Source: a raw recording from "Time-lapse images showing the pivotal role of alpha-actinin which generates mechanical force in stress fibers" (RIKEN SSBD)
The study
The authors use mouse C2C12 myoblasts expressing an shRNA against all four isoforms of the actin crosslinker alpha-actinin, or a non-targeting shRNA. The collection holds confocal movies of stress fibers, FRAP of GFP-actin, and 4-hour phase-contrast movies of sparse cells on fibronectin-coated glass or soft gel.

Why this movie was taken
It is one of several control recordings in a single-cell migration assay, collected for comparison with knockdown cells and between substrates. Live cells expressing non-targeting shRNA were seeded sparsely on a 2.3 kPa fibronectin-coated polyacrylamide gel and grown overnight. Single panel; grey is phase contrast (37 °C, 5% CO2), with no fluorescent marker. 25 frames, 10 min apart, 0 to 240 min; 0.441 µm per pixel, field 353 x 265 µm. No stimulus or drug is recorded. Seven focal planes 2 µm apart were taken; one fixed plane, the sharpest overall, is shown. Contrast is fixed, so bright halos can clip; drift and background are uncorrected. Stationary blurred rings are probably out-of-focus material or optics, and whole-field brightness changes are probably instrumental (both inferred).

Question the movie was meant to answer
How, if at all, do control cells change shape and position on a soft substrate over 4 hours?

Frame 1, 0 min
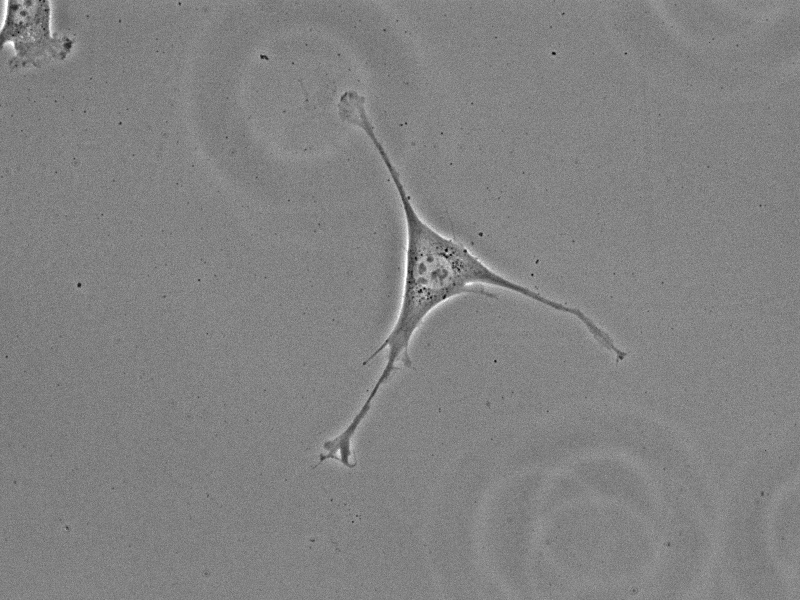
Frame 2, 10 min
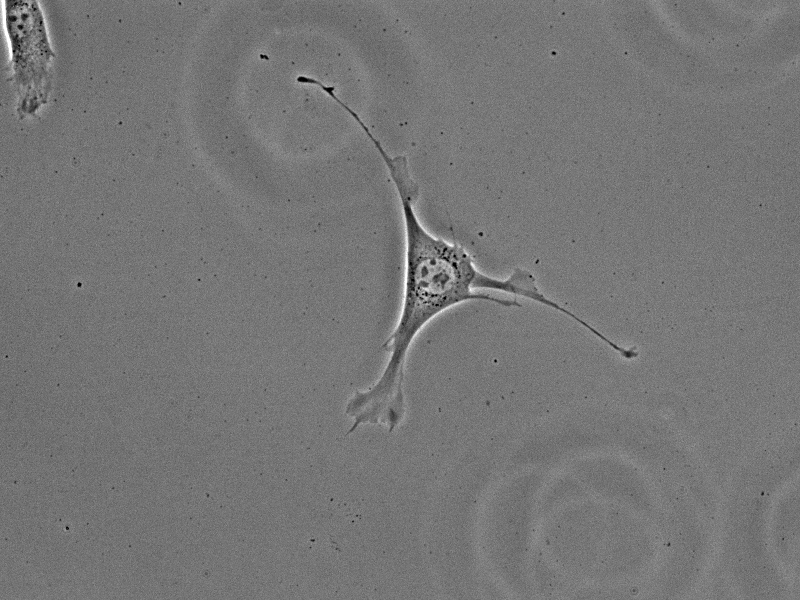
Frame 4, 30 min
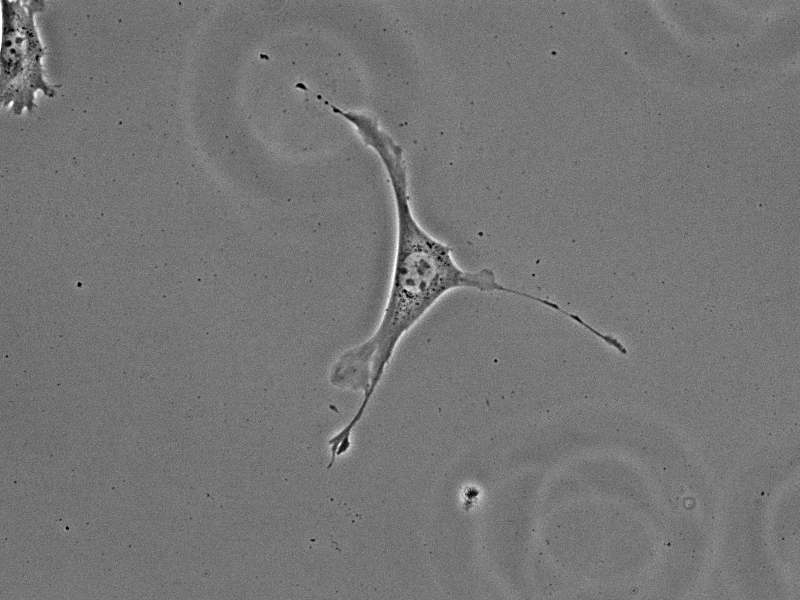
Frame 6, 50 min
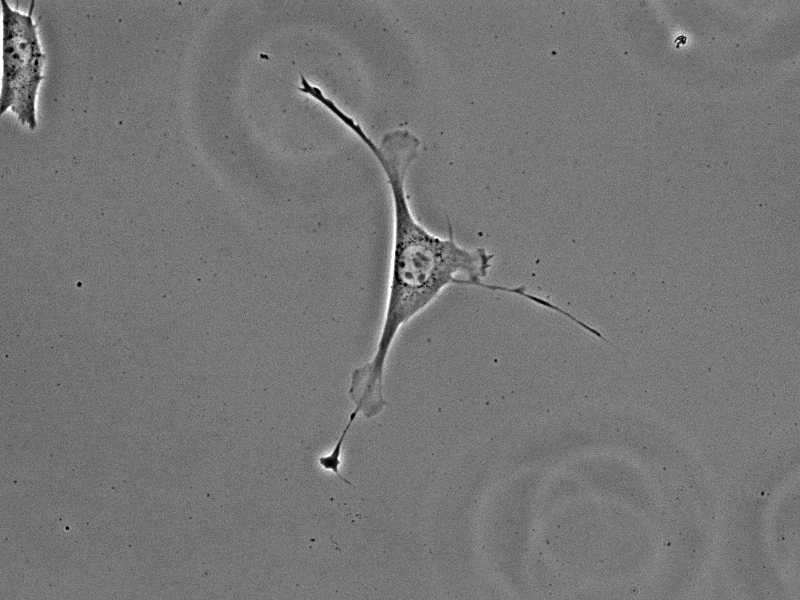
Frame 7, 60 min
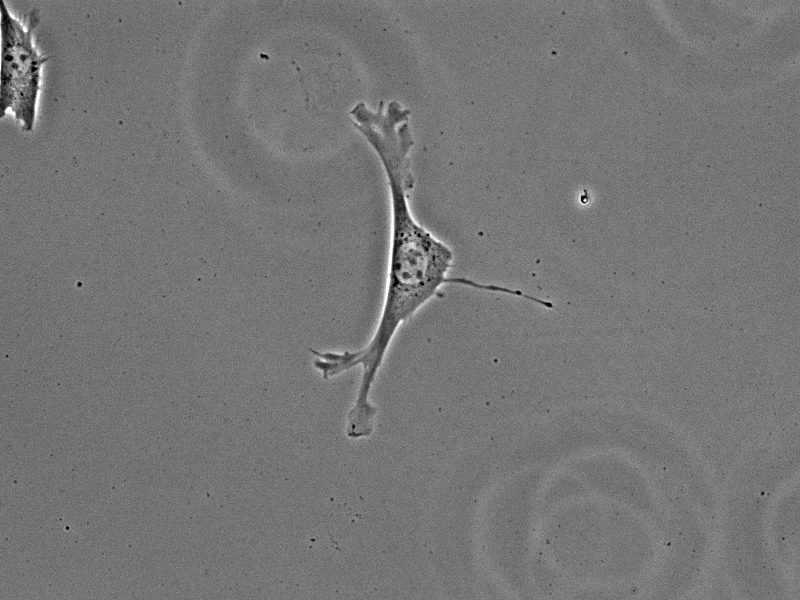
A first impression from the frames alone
Arm ends withdraw 20-30 µm and then regrow to almost the same spots on the gel, several times. Seen: the lower tip occupies one site at 0, 30 and 50 min. At 40 min a separate dense bead lies there while the foot is withdrawn. From 120 min the tip adopts a second site, leaves it at 170 and 210 min, and by my reading of the sheets returns to within roughly 5 µm by 200 and 220 min. The upper tip returns close to one place at 130-140, 170-180, 220 and 240 min. On the lower arm's side branch, a thread at 120-130 min becomes a fan at 140 min and a stalk near the same place at 150 min. Inference: an invisible tether, membrane residue, surviving adhesion or locally altered fibronectin may act as spatial memory, so much apparent random protrusion would be re-exploration of a few sites. A limit on arm length along a fixed axis could also produce repeated endpoints. The notes mention some returns but do not treat site fidelity as a property of the whole cell.

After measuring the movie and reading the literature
Do a cell's arm tips revisit spots? Unproven
A crawling mouse muscle-precursor cell pulls in its long arms by 10-30 µm and pushes them out again, and two regrowths of one arm landed within about 2 µm of an earlier spot, but in the three arms measured such hits were not more frequent than simple back-and-forth growth could give.

The tests that would settle cause, namely imaging adhesions, membrane and fibronectin every few seconds, cannot be run on phase contrast at 10-min spacing. The test that could be run, whether returns exceed simple regrowth along an axis, came out against the memory idea in 3 of 3 arms in two control cells.

What is seen: on a stable field two long arms shorten by 10-30 µm and lengthen again. The best case is the lower arm. Its tip stays at one spot from 120 to 160 min, leaves, and is back at 200 and 220 min, 1.9 and 0.4 µm from earlier positions. The other four late extensions miss by 7-13 µm. No thread or residue above background was found between the shortened arm and the empty spot at 170 or 210 min, while the same measure picks up threads at 40 and 130 min.

Parts of the first description fail. The 'separate' bead at 40 min is tied to the foot, so 30-50 min is one stay. The upper tip at 220 and 240 min misses by 7.5 and 10 µm. The side branch moved 17 µm between 130 and 140 min.

Against arms regrowing along the same slowly turning line, distinct returns within 2.5 µm were 4 v 2.3 expected (lower, p=0.19), 2 v 4.5 (upper, p=0.92) and 4 v 2.6 (replicate, p=0.26). Measurements against my reading: an earlier version was significant for the lower arm, I think because it counted every frame of the 40-min stay; 18% of jittered lower-arm tracks reach p<0.05; and power falls from about 0.9 for strong site fidelity to 0.54 when only a fifth of frames sit at a site. Strong fidelity is unlikely; weak fidelity in one arm is untested.

Could the data handling produce it? One of seven focal planes is shown, so a thread out of plane could vanish and a thin tip could look withdrawn; 10-min sampling hides what happens between frames; and hand-picked tips on branched ends make counts soft. Drift cannot explain it.

The preferred account is ordinary back-and-forth arm growth, with some tips left anchored on threads; it is inferred, and merely not rejected. The nearest paper opened, PMC8257581, already shows cells attracted to their own footprints; respreading along retraction fibres (PMC7614879) and anchored cycling lamellipodia on soft gel (PMC4167701) cover the other proposed mechanisms. What would be new is memory at a single arm tip, and this movie does not show that. The likely source, PMC9958379, could not be opened.

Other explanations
1. Thin tether or retraction fibre guiding regrowth (about 12% for the 200 and 220 min returns). For: threads at 40 and 130 min (contrast -11, -31); faint fibres beyond tips in the replicate by eye. Against: none above background at 10, 60, 170, 190-210 min (eye check). One focal plane of seven, so an out-of-plane or very thin thread could be missed.
2. Local memory of the gel: invisible adhesion, membrane or fibronectin (about 12%). For: the two tight returns without visible link. Against: no residue at site 2 in its gaps; visible specks near the early upper track at 60-100 min did not hold the tip, which later went about 35 µm beyond; 4 of 6 late misses. Needs adhesion and matrix imaging, which do not exist here.
3. Hand-digitising and choice of 'the tip' on branched ends (about 9%). Jitter of 1.2 µm moves the lower-arm count from 1 to 8 (mean 3.8), so the count itself is soft.
4. Drift, splicing or focus artefact (about 2%): drift is sub-pixel and shapes differ in every frame.

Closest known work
Nearest opened: PMC8257581 (passages read). MDCK, Caco2 and, more mildly, RPE1 cells leave long-lived footprints (fibronectin and laminin shown) and are drawn to visited areas. Same: attraction to visited substrate. Differs: whole-cell paths over hours to days, no single arm tips, no myoblasts. Left as new: only the possible tip-scale version, which this movie does not establish.
PMC7614879 (passages read): daughters respread along retraction fibres to the mother's footprint. Same: guided return to old places. Differs: after mitosis, tethered.
PMC4167701 (passages read): filopodial adhesions support cyclic lamellipodial protrusion and retraction on fibronectin glass and 7.4 kPa gel. Same: anchors with cycling membrane on soft gel. Differs: micrometre scale, spreading fibroblasts.
PMC7617726 (search abstract only; not opened): migrasomes on retraction fibres, a possible identity for the beads.

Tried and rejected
1. First null: no excess (lower p=0.94, upper p=0.82-0.92, replicate p=0.47-0.63), but the length-shuffle form detected planted sites only 0-12% of the time, so discarded.
2. Second null, power 0.85-1.00: lower arm significant for pairs (p about 0.000-0.003) and for returns in one form (p=0.025; other form 0.16); upper p=0.54-0.95; replicate p=0.23-0.79. It counts each frame of the 40-min stay separately.
3. Final null, stays collapsed, results for lower / upper / replicate with drifting axis: 2.5 µm p=0.19/0.92/0.26; 4 µm 0.54/0.84/0.39; 6 µm 0.83/0.97/0.37. Planted-site power (1 µm jitter) 0.88, 0.73, 0.40; with AR direction 0.83, 0.42, 0.03. So the 6 µm negatives mean little. Power was simulated only on the lower-arm geometry.
4. Weak-fidelity power, false positives (0.01) and digitising jitter: a check.
5. Row-minimum shaft tracking failed when fans crossed the row; not used.
6. Not possible here: adhesion, membrane or fibronectin imaging, faster sampling, other focal planes; source paper unreadable.

